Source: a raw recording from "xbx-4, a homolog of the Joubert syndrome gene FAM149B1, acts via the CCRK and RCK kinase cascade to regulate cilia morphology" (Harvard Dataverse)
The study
The authors film GFP-tagged XBX-4, the worm homolog of the Joubert syndrome protein FAM149B1, in sensory cilia of live C. elegans, in wild type and in dyf-18 mutants (DYF-18 is the worm CCRK kinase). Amphid, phasmid and AWA cilia were recorded for kymographs and particle velocities.

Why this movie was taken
It is one of many recordings in that collection, here the tail of a dyf-18 mutant at the phasmid sensory cilia. All deposited recordings are included, used for kymographs or not, so particle movement should not be assumed. Grey is XBX-4::GFP, expressed from the xbx-4 promoter (promoter and tag order inferred from the file name); dendrites and tissue autofluorescence may also appear. No label identifies individual structures. Single plane, one channel (488 nm), 512 x 512 px, 0.133 µm per pixel (field about 68 µm); 249 frames, 0.301 s apart, 0 to 74.6 s. No stimulus is recorded; age, immobilisation and orientation are unknown. Light smoothing, fixed contrast with gamma 0.5 (brightest spots may clip), no bleach correction; no drift or focus correction was applied in preparing this copy. Whether the authors aligned the stack beforehand is unsure.

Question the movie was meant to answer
In a dyf-18 mutant, where is XBX-4::GFP in the phasmid cilia, and does any of it move along them; if so, in which direction and how fast?

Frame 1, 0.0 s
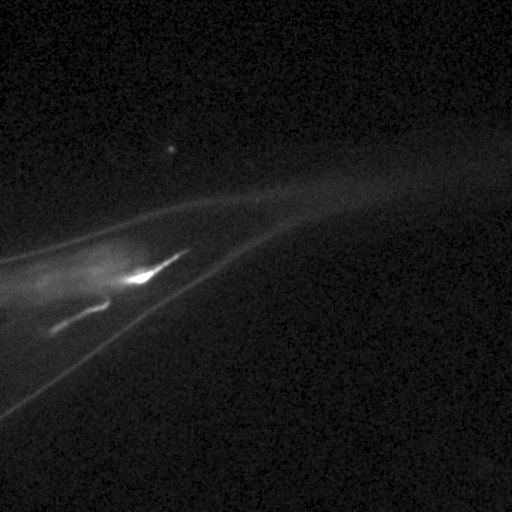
The phasmids are paired sensory organs in the worm's tail, where the PHA and PHB neurons send dendrites back toward the tail tip, each ending in a cilium. In *C. elegans* generally, kinesin-II and OSM-3 carry intraflagellar transport (IFT) trains outward from the ciliary base and dynein-2 returns them. The kinases DYF-18 (CCRK) and DYF-5 (MAK) influence motor behaviour and cilium length. The experiment asks where XBX-4 goes without DYF-18, and whether any of it travels with this transport.

At the start, XBX-4::GFP is most concentrated in a swelling about 4 µm long, probably the dendritic endings and ciliary bases of one phasmid, bright enough to clip. A thin process continues about 6 µm toward the narrowing tail, presumably cilia, so some XBX-4 apparently extends beyond the base. Its uneven, fading signal could reflect protein distribution, overlapping cilia or a tip leaving focus. A second, dimmer process with a bent end may be a cilium or dendrite of another neuron; without a bright base in view, I cannot assign it. The diffuse glow anterior to the swelling is probably tissue autofluorescence or out-of-focus signal. A single frame cannot show movement, and without wild type, basal enrichment cannot be attributed to losing DYF-18.

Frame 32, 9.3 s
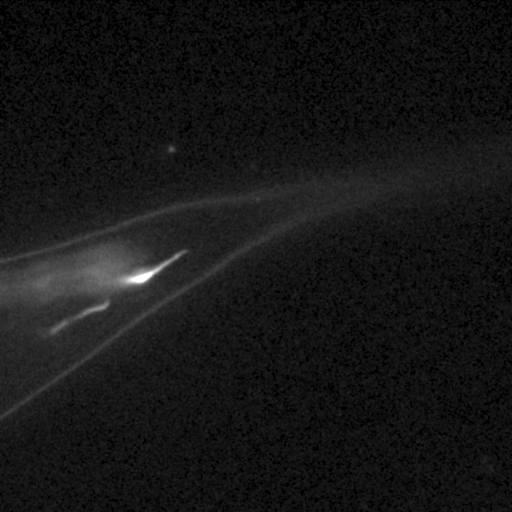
XBX-4 starts to show slow outward movement along the probable cilium while most of it stays at the base. Two enrichments that lay about 1 and 2.3 µm beyond the swelling at 0 s drift tipward over the first 2–3 s, to roughly 1.9 and 3.3 µm, before fading into the shaft. That is about 0.3–0.45 µm/s, a little below the usual worm IFT range of 0.5–1.5 µm/s, and the runs are too short to trust the speed closely. By 9.3 s the inner stretch has evened out, a weak enrichment remains near 3.8 µm, and the end is slightly brighter, so the earlier fading toward the tip was not a fixed shortage of XBX-4.

The XBX-4 signal also begins to fade. The dimmer anterior shoulder of the swelling and the cilium each lose about 15%, while the diffuse anterior glow does not change. Bleaching is the likeliest cause; the brightest core is clipped and cannot report loss or exchange. The second process keeps its shape but dims, most along its anterior part and at its bend.

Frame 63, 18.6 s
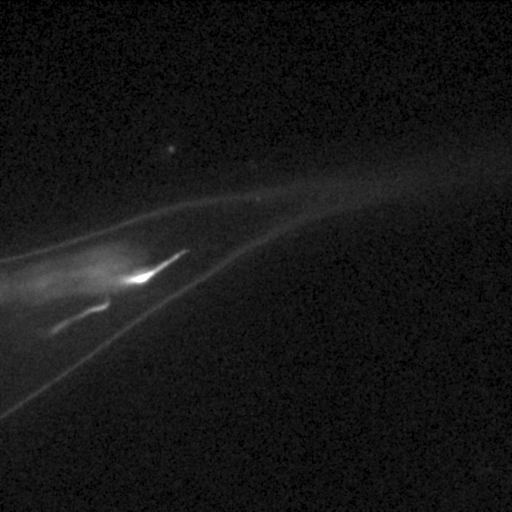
XBX-4 travels outward along the probable cilium as a discernible cluster. It can be followed from about 0.8 µm beyond the swelling at 10 s to 3.6 µm at 18 s, an average of about 0.34 µm/s, which is directed movement toward the tip but slower than typical worm IFT. A motor carrying XBX-4, or a train that repeatedly stalls, would explain such a steady run better than diffusion or focus, which would not advance a patch continuously in one direction.

The bright distal patch at 18.6 s is partly this cluster arriving at a place near 3.8 µm that is enriched throughout the interval. That fixed enrichment could be a change in axoneme structure or the end of one of two overlapping cilia. The patch near 2 µm is a second, fainter cluster behind it, not the one seen at 0 s.

The cilium neither lengthens nor shortens. The basal pool is still dominant but shrinking: its clipped area is about a third smaller than at the start, consistent with bleaching. The second process keeps its course and hooked end, with no sign of remodelling.

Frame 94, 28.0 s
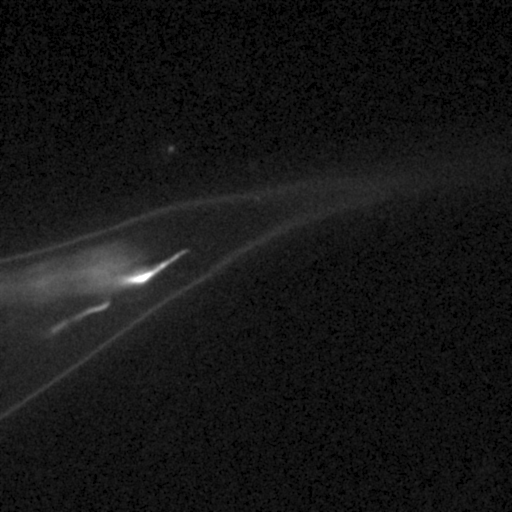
A new XBX-4 cluster leaves the probable ciliary base and moves out along the cilium. It emerges at about 19–20 s, lies 0.4 µm beyond the swelling at 21 s and reaches about 1.6 µm at 28.0 s, a steady 0.17 µm/s. The bright inner patch at 28.0 s is therefore not the 18.6 s patch shifted inward. That fainter cluster had already moved on, from about 1.5 µm at 17 s to 3.1 µm at 25 s, or roughly 0.2 µm/s. Both runs head tipward, and the base barely shifts, so tissue movement does not account for them.

This is several times slower than typical worm IFT. In wild-type phasmid cilia, kinesin-II molecules creep at about 0.1–0.35 µm/s through the transition zone, then speed up beyond about 1 µm [PMC11043347]; these XBX-4 clusters stay slow farther out than that. No motor is labelled, so a kinesin-II-driven train is only a guess.

The cilium keeps its length and course. The second process has lost most of its visible upturned tip while its shaft remains, more likely through focus than local loss of XBX-4.

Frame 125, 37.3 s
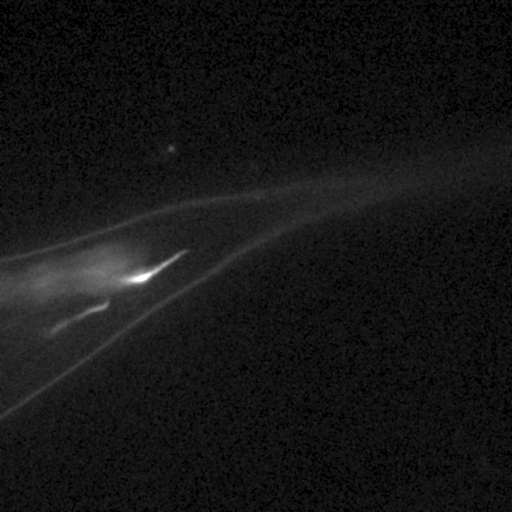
The XBX-4 cluster that left the base continues outward along the probable cilium. It moves from about 1.6 µm beyond the swelling at 28.0 s to about 3 µm at 37.3 s, still at about 0.17 µm/s, weakening as it goes. The shaft looks more even because this cluster has left the inner stretch and is nearing the persistent enrichment at 3.8 µm, not because a fixed patch has dissolved. A fainter cluster may follow, from about 0.5 µm at 30 s to 1.4 µm at 34 s. Such a long run in one direction supports slow directed transport over repeated flicker at a favoured site. No inward run stands out. The cilium's length and course are unchanged, and the basal pool persists as its signal fades.

The second process shows its upturned tip again, faintly, in about its original place. Lasting local loss of XBX-4 or irreversible bleaching therefore cannot alone explain the dimming at 28.0 s; the tip probably moved out of focus and back, although XBX-4 re-entering it remains possible.

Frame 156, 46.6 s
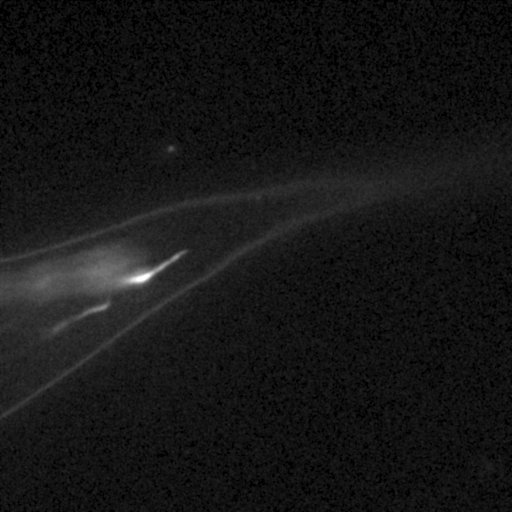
XBX-4 clusters keep moving outward along the probable cilium, and the outer part is now favoured because several have gathered there. The cluster followed since about 20 s reaches about 3.6 µm beyond the swelling by 40 s, and another can be seen moving from about 3.0 µm at 44 s to 3.4 µm at 46.6 s. Both feed the enrichment near 3.8 µm, which stays in one place as clusters reach it. Transported XBX-4 may slow or pile up there, or the site may be where two cilia overlap.

A further cluster has left the base. It lies about 0.8 µm beyond the swelling at 42 s and 1.2 µm at 46.6 s, moving at only about 0.1 µm/s. The stretch around 2–3 µm is dim because it lies between this cluster and the ones ahead.

The basal pool continues to dim, its anterior shoulder most clearly, while the cilium also fades; bleaching fits this better than XBX-4 leaving the base. The cilium keeps its length and course. The second process keeps its shaft, but its upturned tip is again more diffuse, consistent with small focus changes.

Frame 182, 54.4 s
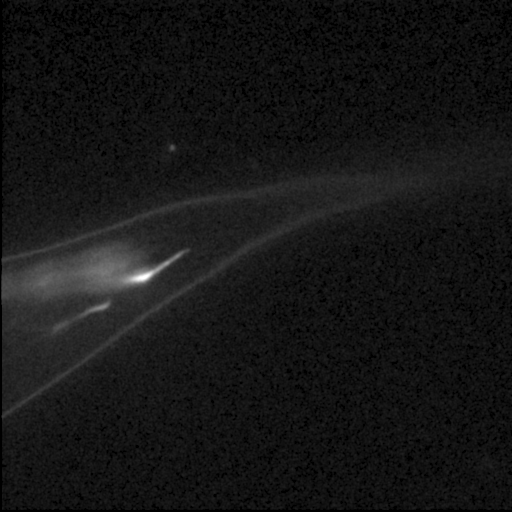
XBX-4 advances slowly outward in the inner half of the probable cilium. The cluster that lay about 1.2 µm beyond the swelling at 46.6 s can be followed continuously to about 2.1 µm at 54.4 s, roughly 0.1 µm/s. This is the enrichment now seen in the inner shaft, so it came from the base and not from the outer patch; nothing moves inward between the two. The material near 3.8 µm lingers for several seconds and then weakens, which makes the cilium look more even. Clusters therefore move slowly and probably collect for a time in the outer cilium, but I cannot see whether they unload there, return dimly or continue to the tip.

The tip now reaches about 0.2 µm farther, but the base, the second process and a spot outside the worm have shifted the same way. A blank margin at the image edge suggests the stack was aligned, so I would not read this as ciliary growth. The second process keeps its shaft and a faint upturned tip, with no sign of remodelling.

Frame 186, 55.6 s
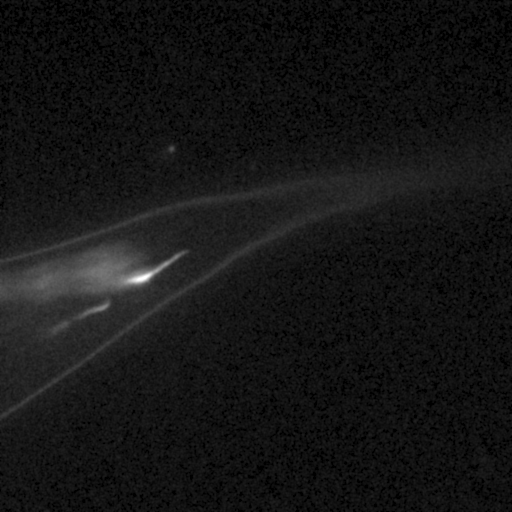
The slow XBX-4 cluster in the inner cilium is still present about 2.1–2.4 µm beyond the swelling, softer than before. A step of about 0.3 µm is expected if it keeps moving tipward, and one this small cannot be separated from noise and frame displacement in 1.2 s alone. A bright cluster at typical worm IFT speeds would have covered roughly 0.6–1.8 µm, so this one is clearly not travelling that fast. Dimmer, faster trains could still pass unseen. The tip, base and a spot outside the worm shift back together by about 0.2 µm, confirming frame displacement rather than ciliary growth at 54.4 s.

The second process changes more: its signal weakens about 5 µm from the bent end, leaving its anterior segment apparently detached. The anterior half has been fading faster than the posterior half since the start, and this dip comes on top of that. The process probably dips slightly out of focus there, although local XBX-4 depletion is possible; the signal gap does not show that the process has broken.

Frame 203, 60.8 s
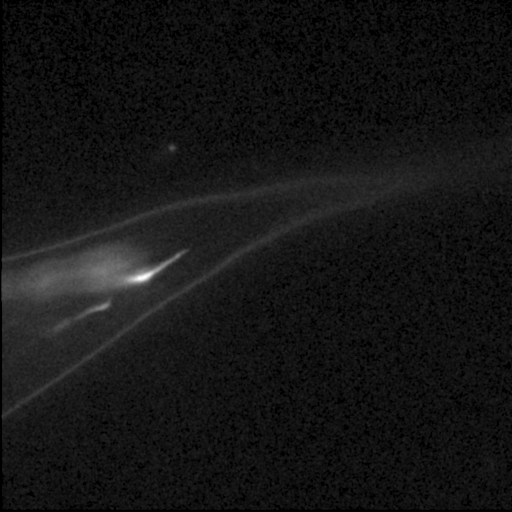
The XBX-4 cluster moves out of the inner cilium and reaches the outer part. Followed continuously, it lies about 2.3 µm beyond the swelling at 55 s, 3.1 µm at 59 s and roughly 3.7 µm at 61 s, so it has sped up to about 0.27 µm/s from about 0.1 µm/s nearer the base. The compact enrichment near 3.8 µm at 60.8 s is this cluster merging with a site that is enriched throughout, while the stretch around 2–2.5 µm dims behind it. Faster movement farther out could reflect leaving the crowded proximal axoneme or a change of motor; without a motor marker both are guesses. It is still slower than typical worm IFT. The cilium and its base shift together by about 0.2 µm, so there is no convincing growth.

The second process looks more continuous across the dim stretch seen at 55.6 s, and its upturned tip is slightly clearer. This argues against a break or lasting XBX-4 depletion, and makes brief focus changes the likeliest explanation for that dip.

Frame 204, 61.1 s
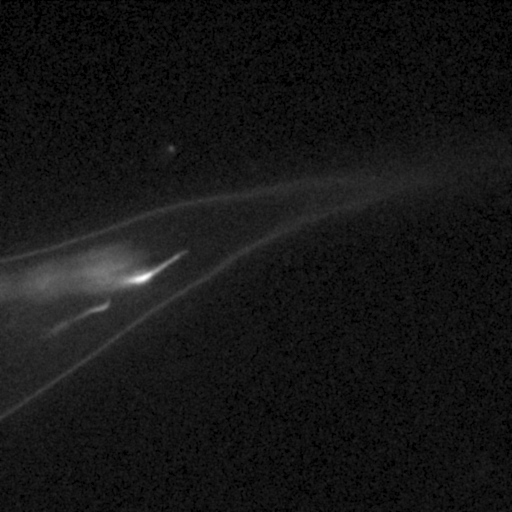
XBX-4 shows no resolvable directed movement along the probable cilium in this 0.3 s, and its large basal pool persists. The enrichment near 3.8 µm stays in place, but the signal just inside it looks more continuous, giving a longer, softer streak. XBX-4 could be spreading along the cilium, but such a change is within the frame-to-frame flicker of this dim stretch. At the cluster's recent speed of about 0.3 µm/s it would move less than 0.1 µm here, which is below what can be seen.

The tip, the swelling, the second process and the spot outside the worm all shift by about 0.2 µm in the same direction, and the blank margin at the image edge disappears. The step is therefore displacement of the whole frame, probably from stack alignment, and gives no evidence that the tail flexed. The second process's continuous shaft and smoother hook again argue against a break.

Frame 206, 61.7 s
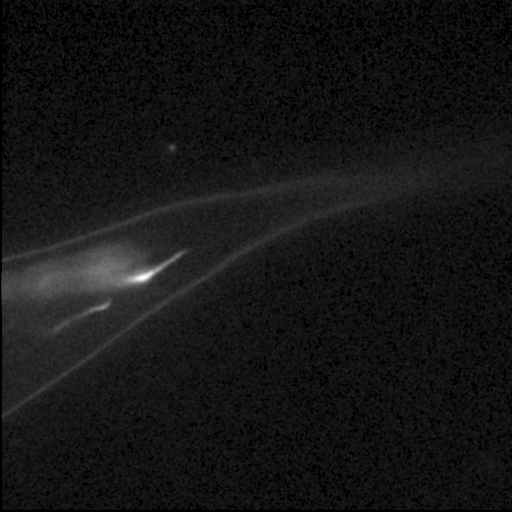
XBX-4 movement cannot be read over this 0.6 s, and the large pool at the probable ciliary base persists. The streak in the outer cilium softens and its brightest stretch lies slightly nearer the tip. A cluster moving at about 0.3 µm/s, as this one did over the preceding seconds, would advance only about 0.2 µm. The swelling, the second process and the spot outside the worm all shift by about that much in a similar direction as the blank margin returns, so no separate ciliary step can be claimed.

The slight bend at the tip has straightened and the end looks blunter, with no clear gain or loss of length. Phasmid cilia are immotile sensory cilia, so this is not active bending; because the whole frame moves and the tip is dim, a focus change is as likely as passive flexing. The second process stays continuous and keeps its hook, while its faint anterior end is a little less visible, in line with its steady fading and small focus changes.

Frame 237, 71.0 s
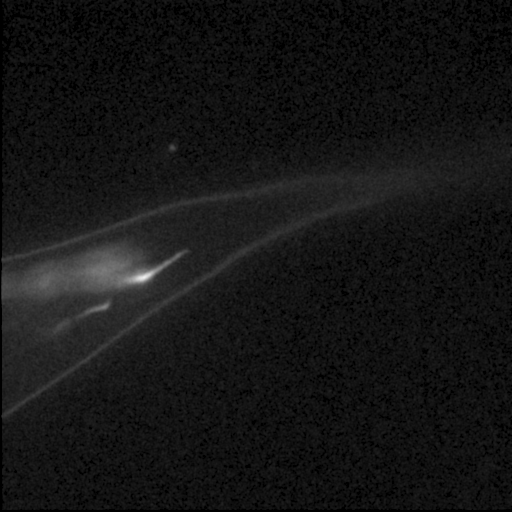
XBX-4 transport becomes harder to see as the signal fades. The cluster that reached the outer cilium continues toward the tip and is lost near 4.5 µm beyond the swelling at about 63–64 s. A much fainter one may move outward from about 1.3 to 2.3 µm between 65 and 69 s, about 0.2 µm/s, but it is close to the noise. At 71.0 s two weak enrichments remain: one near 2 µm, and the persistent one near 3.8 µm, which marks a fixed site more than a moving cluster.

The probable ciliary base still holds most of the XBX-4, but its core is smaller and less intense. Base and cilium each dim by roughly 15–20% over these 9 s, continuing a decline present since the start, while the diffuse anterior glow stays constant. Parallel fading fits bleaching and gives no sign of XBX-4 passing from base to cilium, although some loss into the dendrite cannot be excluded.

The tip shows no convincing growth. The second process again fades partway along its shaft while the hook persists, which combines the faster fading of its anterior half with small focus changes.

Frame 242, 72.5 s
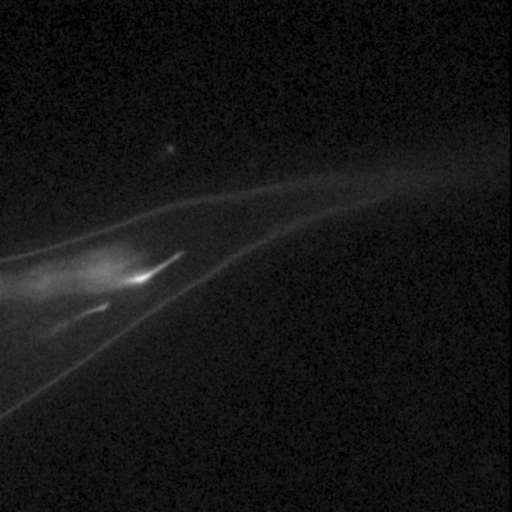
XBX-4 shows no transport I can follow over this 1.5 s, and the probable ciliary base still holds most of it. The enrichment about 4 µm beyond the swelling becomes slightly clearer, while the weaker one near 2 µm blends into a smoother signal. The outer one shifts by about 0.3 µm, but the swelling shifts similarly, leaving little net movement along the cilium. This fits the fixed site seen there throughout. At the slow speeds of the earlier clusters, 0.1–0.35 µm/s, XBX-4 would have moved only 0.15–0.5 µm, too little to separate from this displacement; a bright train at typical worm IFT speeds would have covered roughly 0.7–2.2 µm and is not seen.

The second process and a spot outside the worm shift in a similar direction, so most of the displacement is frame-wide rather than ciliary retraction. The basal pool does not clearly weaken further, giving no new sign of XBX-4 loss. The second process's hook softens slightly, consistent with a small focus change.

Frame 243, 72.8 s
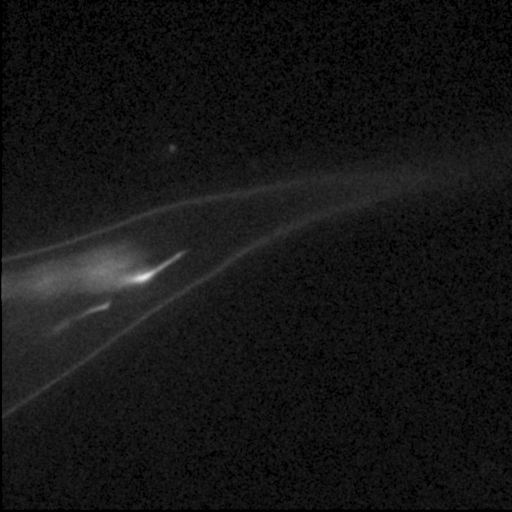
XBX-4 shows no resolvable transport along the probable cilium in this 0.3 s, and most of it remains at the probable ciliary base. The outer enrichment softens into a streak and shifts about 0.3 µm toward the tip, about the distance an IFT train could cover. The basal swelling and a spot outside the worm shift by about the same amount in a similar direction, and a blank margin appears at the image edge. The step therefore mostly reflects whole-frame displacement, probably from stack alignment, and supports neither outward transport nor growth.

The outside spot also blurs as the outer enrichment softens, so focus or motion blur can explain this better than XBX-4 dispersing. The slight sharpening of that enrichment at 72.5 s probably belongs to the same flicker. The second process keeps its shaft and hook, with no sign of remodelling.

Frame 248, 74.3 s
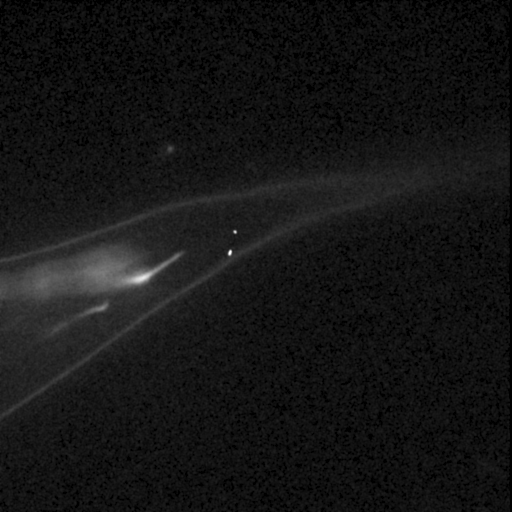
XBX-4 shows no transport I can follow in these last 1.5 s: most of it stays at the probable ciliary base, and the signal beyond blends into an even shaft as the outer enrichment softens. The tip and swelling shift anteriorly by about 0.3 µm. The spot outside the worm moves by the same amount, so this is frame displacement rather than retraction or retrograde IFT. The second process shows its upturned hook more clearly, again consistent with focus.

Two sharp, saturated points appear only in this frame, posterior to the cilium near the body edge. With no approach from the cilium, they are probably detector hits, not XBX-4 released from the tip.

Over the recording, XBX-4 remains mainly basal and also extends along the cilium, where successive clusters have moved outward at about 0.1–0.35 µm/s, most clearly at 10–18, 20–40 and 42–63 s. No comparable inward movement stands out. This slow outward transport is now too dim or too brief to follow, and faint faster trains are not excluded.

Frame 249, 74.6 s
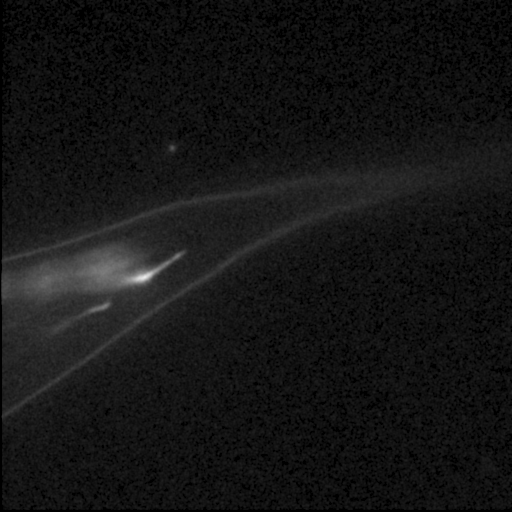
XBX-4 still shows no transport I can resolve over this final 0.3 s, and the probable ciliary base keeps most of it. A weak enrichment reappears about 4 µm beyond the swelling, where the shaft looked even at 74.3 s. XBX-4 could be gathering there, but a change this fast and faint is within the flicker already seen between neighbouring frames, so a slight focus change is at least as likely.

The cilium is not growing: its tip, the swelling and the spot outside the worm all shift posteriorly by about 0.3 µm, and the blank margin returns, so this is frame displacement, probably from alignment. It largely undoes the anterior shift at 74.3 s, which supports reading that step as neither retraction nor retrograde IFT.

The two saturated points have vanished, further favouring detector hits over released XBX-4. The second process keeps its shaft, but its hook softens again, consistent with focus.

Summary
In phasmid neurons, dendrites end in immotile sensory cilia. In other worm studies, kinesin-II and OSM-3 drive IFT outward and dynein-2 returns it; DYF-18 activates DYF-5, and their loss lengthens cilia [PMC9391949]. Throughout this dyf-18 recording, XBX-4 is most concentrated in a probable ciliary-base swelling and extends about 5.5–6 µm beyond it, probably into cilia.

XBX-4 also moves. Successive clusters travel slowly outward: from 0.8 to 3.6 µm beyond the swelling at 10–18 s (0.34 µm/s), from the base to 3.6 µm at about 20–40 s (0.17 µm/s), and from 0.8 µm at 42 s to the outer cilium by 63 s (0.1 µm/s, rising to about 0.27 µm/s). A fixed enrichment near 3.8 µm stays in place throughout and brightens as clusters arrive.

Base, cilium and second process all fade from the start, the cilium to about half, while the diffuse anterior glow is unchanged, so bleaching is likely. Shifts of 0.2–0.3 µm late in the movie involve the whole frame; the cilium does not clearly grow or retract.

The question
Largely answered for this animal. XBX-4 is mostly at the probable ciliary base, with a weaker pool along the cilium; without markers, these compartments are inferred from shape. Some of it moves outward at about 0.1–0.35 µm/s, and the outward bias is far stronger than any inward one. No retrograde movement is resolved. Regular bright trains at 0.7–1.2 µm/s would have shown, but trains carrying about 5% of the local signal would not.

Another dyf-18 recording from the collection shows the same slow outward tracks, near 0.2 µm/s, and a third shows them weakly. One of two wild-type recordings has a weak outward bias near 0.6 µm/s; the other shows no clear tracks. So slowing through loss of DYF-18 is suggested, not established, with so few animals.

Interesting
1. The clusters are slower than typical IFT. In wild-type phasmid cilia, kinesin-II moves at 0.1–0.35 µm/s only across the transition zone, about the first 1 µm [PMC11043347]; here the slow movement reaches 3–4 µm. Loss of DYF-5 is reported to reduce kinesin-2 speed [PMC9391949], so impaired motors could explain it. I am confident of direction and slowness, not of the motor. Two-colour imaging with KAP-1, OSM-3 or an IFT-B marker would show what carries XBX-4.

2. The fixed enrichment at 3.8 µm could mark the doublet-to-singlet transition of the axoneme [PMC4263411], or the end of one of two overlapping PHA and PHB cilia. Confidence is high that it is fixed, low on its cause. Single-neuron labelling would separate these.

3. A second process carries XBX-4 without a bright base in view, and its anterior part fades to about 30% against 60% posteriorly. Faint streaks suggest movement toward its hooked end at about 0.4–0.5 µm/s, with low confidence. It could belong to the other phasmid or to PQR, whose ciliated dendrite ends beside the left phasmid [PMC3176756]. Neuron-specific markers would identify it.

